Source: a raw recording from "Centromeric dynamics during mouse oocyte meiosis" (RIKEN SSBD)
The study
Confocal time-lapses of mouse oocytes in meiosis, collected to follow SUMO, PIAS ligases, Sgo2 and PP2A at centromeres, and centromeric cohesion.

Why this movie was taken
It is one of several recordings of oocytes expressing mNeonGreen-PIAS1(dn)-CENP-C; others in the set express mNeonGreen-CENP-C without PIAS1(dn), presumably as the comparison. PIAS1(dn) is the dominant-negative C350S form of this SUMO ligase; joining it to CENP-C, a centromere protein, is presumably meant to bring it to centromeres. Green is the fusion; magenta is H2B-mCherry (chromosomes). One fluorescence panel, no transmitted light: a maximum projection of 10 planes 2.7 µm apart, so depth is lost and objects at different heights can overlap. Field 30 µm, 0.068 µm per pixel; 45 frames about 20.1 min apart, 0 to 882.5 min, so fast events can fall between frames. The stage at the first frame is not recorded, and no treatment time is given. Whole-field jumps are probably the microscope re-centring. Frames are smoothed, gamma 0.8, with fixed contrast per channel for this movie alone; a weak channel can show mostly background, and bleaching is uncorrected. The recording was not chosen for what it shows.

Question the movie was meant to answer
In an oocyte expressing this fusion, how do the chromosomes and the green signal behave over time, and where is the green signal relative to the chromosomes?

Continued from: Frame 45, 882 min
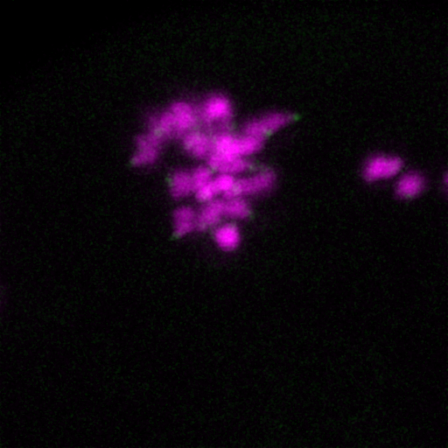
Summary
Bivalents are homologue pairs held by chiasmata and arm cohesin; kinetochore–microtubule pulling aligns them until separase parts the homologues, while protected centromeric cohesin normally keeps sisters together until anaphase II. This oocyte began with chromatin around its nucleolus in a nucleus that excluded the fusion (0 min) and had condensed bivalents by 20 min, so the envelope broke down between. Bivalents spread into a broken ring by 100 min. From about 140 to 301 min many stretched along a shared axis with centromeres toward opposite ends, suggesting a bipolar, unlabelled spindle, but several lagged and no tight plate was seen. Homologues separated between 301 and 321 min. Retained chromosomes clumped (341–381 min) and were individual again from 421 min without forming an interphase nucleus, indicating meiosis II. Until 882 min they gathered transiently (521, 702, 862 min) and loosened again, with small outliers on both flanks and no coordinated anaphase II. Emi2-dependent arrest could explain the persistence, but not readily the disorder.

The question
The movie answers most of it. The fusion is mainly outside the nucleus at 0 min, coats whole chromosomes with foci at 20–40 min, fades from arms to about a third of its peak by 100 min and is then mainly focal. It recoats chromosomes at meiosis I exit (341–381 min) and becomes focal again by 401 min. Foci at bivalent ends (100, 201 min) fit telocentric centromeres, though no independent marker confirms this. Weak foci persist in meiosis II (501, 882 min). Chromosome behaviour is clear in outline: delayed alignment, homologue separation by 321 min, then unstable gathering. Many meiosis II strays hold only about 0.6 of an average dyad's H2B, so premature sister separation is likely but not proved. Two sibling oocytes with the fusion also scatter in meiosis II, while one expressing CENP-C alone keeps a compact, ordered group of mostly paired bodies. That links scattering to the fusion, but so few oocytes cannot establish it or show that centromeric SUMOylation changed.

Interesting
1. The arm coat appears just after envelope breakdown, fades as prometaphase proceeds and returns at meiosis I exit, while foci stay. Arm binding limited by mitotic kinase activity would fit. CENP-C alone behaves similarly, so PIAS1 is not required. The timing is clear, the mechanism a guess; FRAP and kinase inhibitors would test it.

2. Homologues parted by 321 min although one bivalent still lay about 12 µm outside the band at 301 min. The oocyte checkpoint tolerates occasional misaligned bivalents (PMC3898714), and the timing resembles that of one CENP-C-only oocyte, so a weakened checkpoint is not shown. Rods with a single outer focus (241–301 min) may be homologues that parted early; Mad2 and securin reporters with faster imaging would test both.

3. Meiosis II chromosomes never held a stable plate, and small outliers often pointed a focus outward. Freed chromatids in cohesin-depleted eggs scatter and realign similarly (PMC9858517), but small dyads attached to one pole remain possible. Chromosome spreads with centromere counts, Rec8 and Sgo2 staining and labelled spindles would distinguish them. The 481–501 min horseshoe, with tips about 2 µm apart and about as much H2B as a bivalent, could be an unseparated bivalent; spreads would identify that too.

